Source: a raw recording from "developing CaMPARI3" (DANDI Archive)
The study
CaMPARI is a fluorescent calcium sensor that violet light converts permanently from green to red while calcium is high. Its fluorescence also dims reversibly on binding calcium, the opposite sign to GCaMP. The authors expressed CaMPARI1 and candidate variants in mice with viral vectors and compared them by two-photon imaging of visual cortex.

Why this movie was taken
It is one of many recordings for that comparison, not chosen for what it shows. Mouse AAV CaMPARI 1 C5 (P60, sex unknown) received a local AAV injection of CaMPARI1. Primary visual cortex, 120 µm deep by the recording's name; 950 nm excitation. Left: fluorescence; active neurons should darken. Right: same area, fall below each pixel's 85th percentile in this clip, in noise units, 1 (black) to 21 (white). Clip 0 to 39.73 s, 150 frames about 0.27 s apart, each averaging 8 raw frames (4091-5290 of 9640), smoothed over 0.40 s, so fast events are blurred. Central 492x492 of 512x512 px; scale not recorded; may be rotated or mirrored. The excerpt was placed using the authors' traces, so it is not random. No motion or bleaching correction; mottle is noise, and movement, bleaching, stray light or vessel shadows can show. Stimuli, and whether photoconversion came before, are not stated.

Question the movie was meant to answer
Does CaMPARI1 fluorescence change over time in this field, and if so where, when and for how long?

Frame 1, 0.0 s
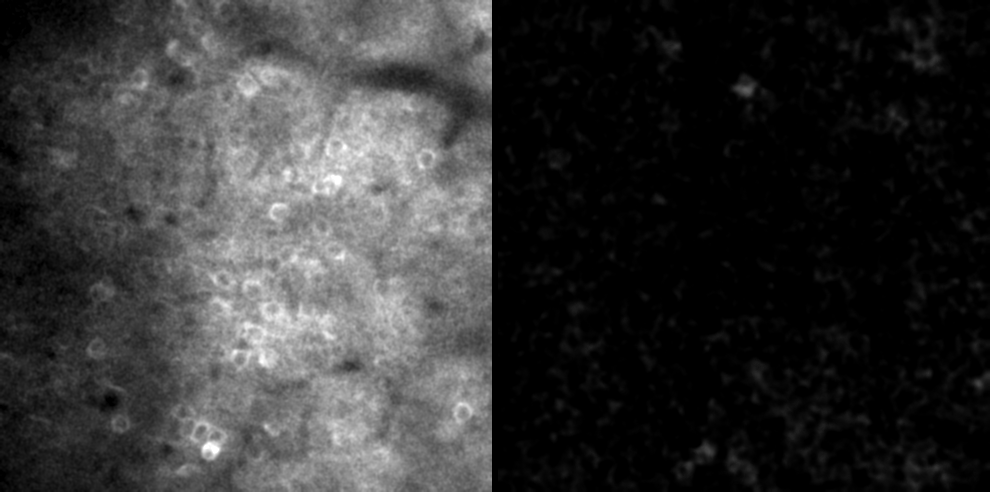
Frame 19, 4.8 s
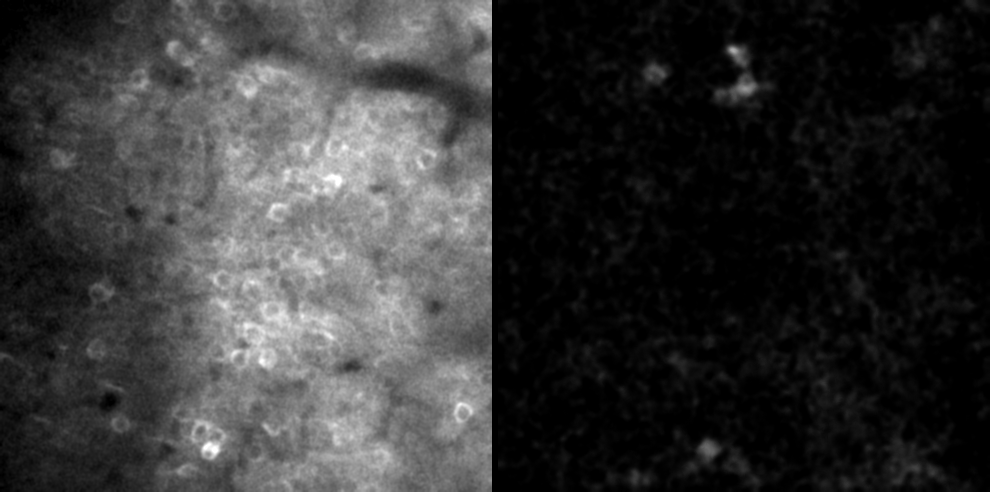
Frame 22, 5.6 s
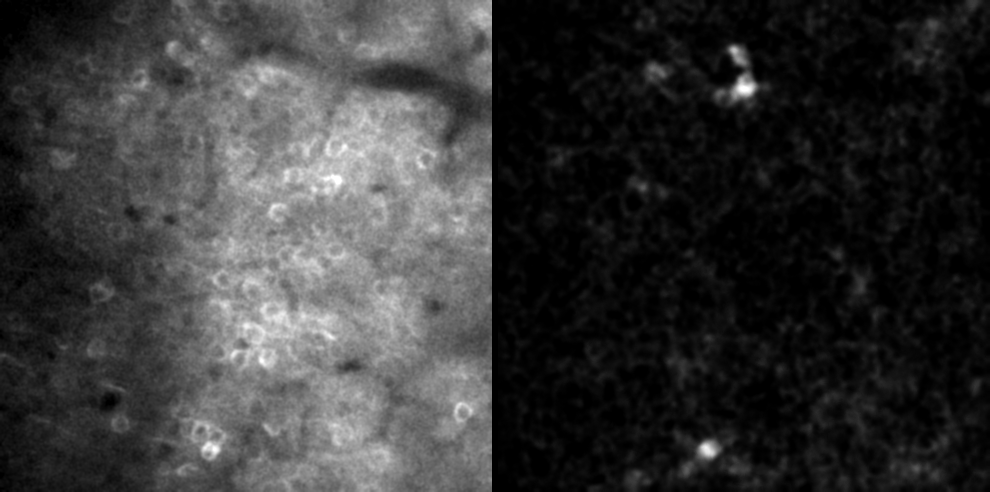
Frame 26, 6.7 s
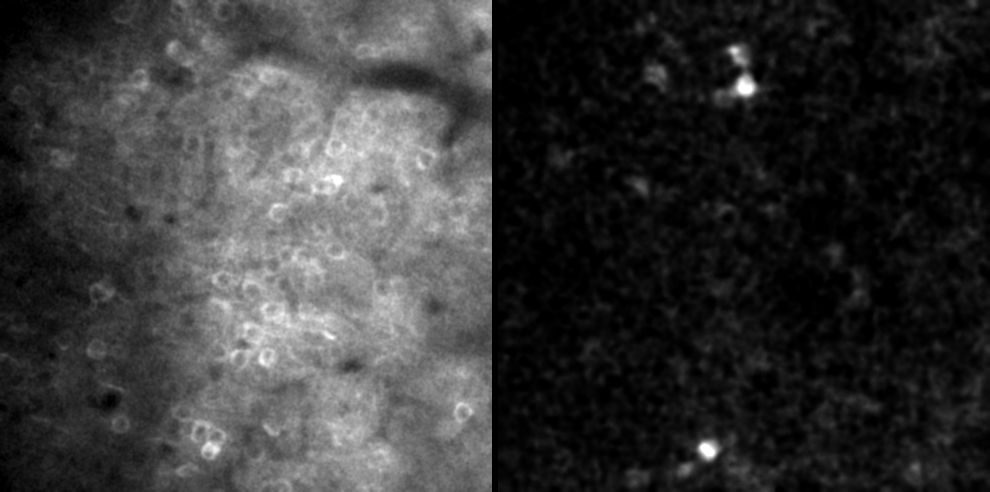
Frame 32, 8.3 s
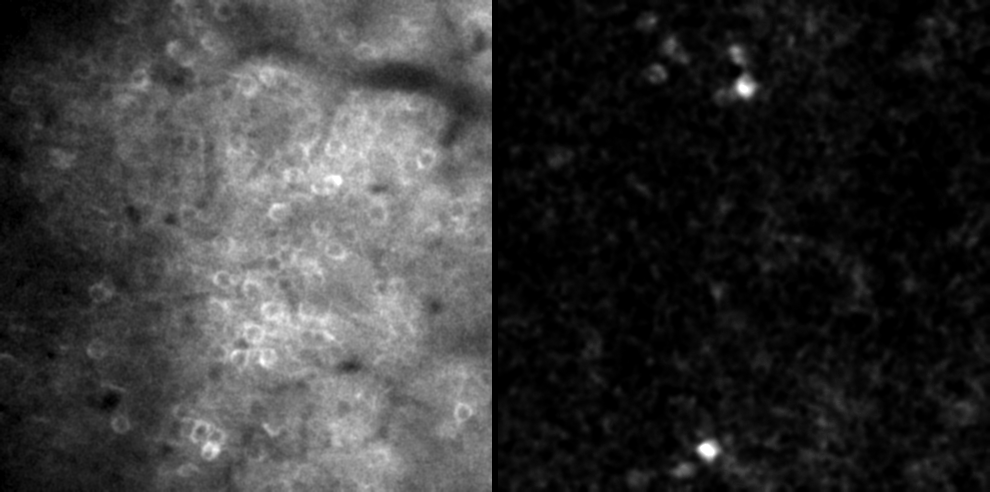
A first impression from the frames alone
The three activity episodes begin about 12 s apart. Seen: the three multi-cell episodes start at about 4.0, 16.3 and 28.3 s, intervals of about 12.3 and 12.0 s. Each comes with shallow field-wide dimming, and quieter, brighter periods precede each onset and close the clip. The clip opens with a fading deficit in the vessel-side soma. It ends at 39.7 s, just before a next onset would be due. The notes treat the episodes separately and do not remark on this spacing. Inference: possible causes are an undisclosed repeating stimulus, a slow cortical state rhythm, or slow vessel oscillation carrying the field-wide part. Known from other work: spontaneous arteriole oscillations run near 0.1 Hz, so blood is a serious alternative for the shared dimming, though less so for compact somatic falls. Two intervals cannot establish a rhythm, and the excerpt was chosen from activity traces.

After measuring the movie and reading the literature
Twelve-second dimming follows a hidden experiment clock
The roughly 12-second spacing of the three bouts of dimming recurs at the same clock time in all six recordings opened, from three mice (18 of 18 predicted times), so it most likely comes from something tied to the experiment, probably an undeclared visual stimulus, and not from a free-running brain or blood-vessel rhythm.

The first reader noticed three bouts of dimming about 12 s apart and offered three causes: an undisclosed stimulus, a slow cortical rhythm, or slow vessel oscillation. No stimulus log, full trace or unstimulated control was available, so the cause stays an inference; the timing can be tested.

The spacing is there. The field mean falls most steeply near 4.3, 16.9 and 28.9 s, and responsive somata darken by up to 19% beyond their surround. Motion and saturation are negligible. Alone, this clip cannot establish a rhythm: 12% of simulated irregular traces match its 12 s autocorrelation, and the middle bout holds three smaller dips.

The other movies settle most of it. I placed six clips from three mice on their recording clocks using the stated raw-frame numbers. They share a 12.02 s period, and dimming begins about 8.2 s after recording onset and every 12 s thereafter: 18 of 18 onsets with a fitted phase, and 17 of 17 when each mouse's phase comes only from the other mice, where 31% would fall as far by chance. Alignment to the recording clock is strong (p = 0.0001) and absent for the clip clock (p = 0.75), so excerpt choice did not create it.

Some measurements go the other way. Thirteen of 31 falls steeper than 1% per second lie off this grid, and local spots reach their deepest point after a predicted onset in 65 of 90 cases, against 36 by chance, weakly in two movies. Spontaneous activity clearly rides on top.

A free-running brain or vessel rhythm cannot know when acquisition began. Something tied to the experiment must set the timing. A machine artefact fits poorly, because different cells respond in different bouts. A visual stimulus fits well: a study with a closely matching set-up (PMC9871923) used 4 s gratings followed by 4 or 8 s of gray, and 4 + 8 is the period found. But the record names no stimulus, and that study's 40 trials would outlast these 321 s recordings, so the exact schedule is a guess.

The shared 1-5% dimming remains unexplained in detail. It may be neuropil calcium or blood absorbing light; gratings lower even GFP fluorescence in mouse visual cortex. Timing does not separate them, and my vessel measure was too crude.

The finding is ordinary but useful to reusers: these six recordings appear to carry an unlabelled clock of 360 frames, starting near raw frame 240. The full traces can check it. No source paper was found.

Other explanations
1) Free-running cortical-state rhythm: about 2% as source of the common timing. For: one clip alone cannot exclude it (p = 0.12). Against: fixed phase to acquisition in three mice. Spontaneous activity may well produce the off-grid falls (13 of 31). 
2) Free-running arteriole vasomotion near 0.1 Hz: about 1%. For: similar frequency in print. Against: the same phase-locking, and compact somatic falls after surround subtraction. Vessel width showed no clear 12 s pattern, but that measure was crude and never validated on a known case, so it counts for little. 
3) Stimulus-driven blood absorption contributing substantially to the field-wide part: about 40%; it would add to rival-free stimulus timing, not replace it. For: gratings lower GFP fluorescence in mouse V1, also in single neurons (PMC12119086). Against as sole cause: soma-specific falls of 10-19%. Timing does not separate them: background half-fall 0.8-1.1 s, somata mostly 0.5-1.9 s, with later ones at 2.1-4.8 s. 
4) Periodic instrument artefact locked to acquisition: about 4%. Against: different somata per bout, fall shrinking from about 5% to 1% across bouts, shifts of at most 0.25 px. Proportionality to brightness excludes an added light step but not a laser-power change, which would however dim all cells alike. 
5) Chance: p = 0.0001. 
6) Excerpt selection: see tried_and_rejected; clip-clock alignment absent (p = 0.75).

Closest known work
Nearest: PMC9871923 (opened, Methods and Fig. 4 caption read): CaMPARI1 versus CaMPARI2 in mouse V1, AAV, 950 nm dynamic recording, 512x512 at 30 fps, 8-direction gratings 4 s on and 4 or 8 s gray, green fluorescence falling in tuned cells; the caption suggests its example traces show such dips (figure not viewed). Same: sensor, area, wavelength, frame rate, a 12 s option. Differs: its 40-trial 12 s schedule outlasts these recordings, and the passages read do not report the shared field-wide dimming. Left as new: only that these unlabelled files carry a 360-frame clock, a data-reuse note. PMC12119086 (opened in passages): grating-evoked falls in GFP fluorescence from hemodynamic occlusion; same kind of shared dimming, different fluorophore. PMC11023696 (opened in passages): spontaneous vasomotion near 0.1 Hz and stimulus-locked vasomotion; similar frequency, different method. PMC6202339 (CaMPARI2; abstract only, not opened).

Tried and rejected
Single-clip rhythm: not significant (p = 0.12). Periods of 6, 8, 8.03, 10, 14 and 16 s gave mean steps of 0.007-0.014 against 0.033 at 12 s; 24 s gave 0.036, but it is twice the 12 s cycle with fewer onsets per phase, so it is not separate evidence and alternate-trial differences are untested. Excerpting and processing: clips were chosen to hold a dip, which could align dips to clip start (rejected, p = 0.75) and inflate dip size, but not fix recording-clock phase; 8-frame averaging (6 in one movie) and 0.3-0.4 s smoothing cannot create a 12 s cycle. I measured the left panel, so the right panel's percentile baseline does not enter. Absolute times assume the stated raw-frame numbers and 30 Hz. The moderate cellular result (65 of 90) and the inconclusive vessel trace are kept as limits. Direction tuning is not testable with two to four onsets per clip.

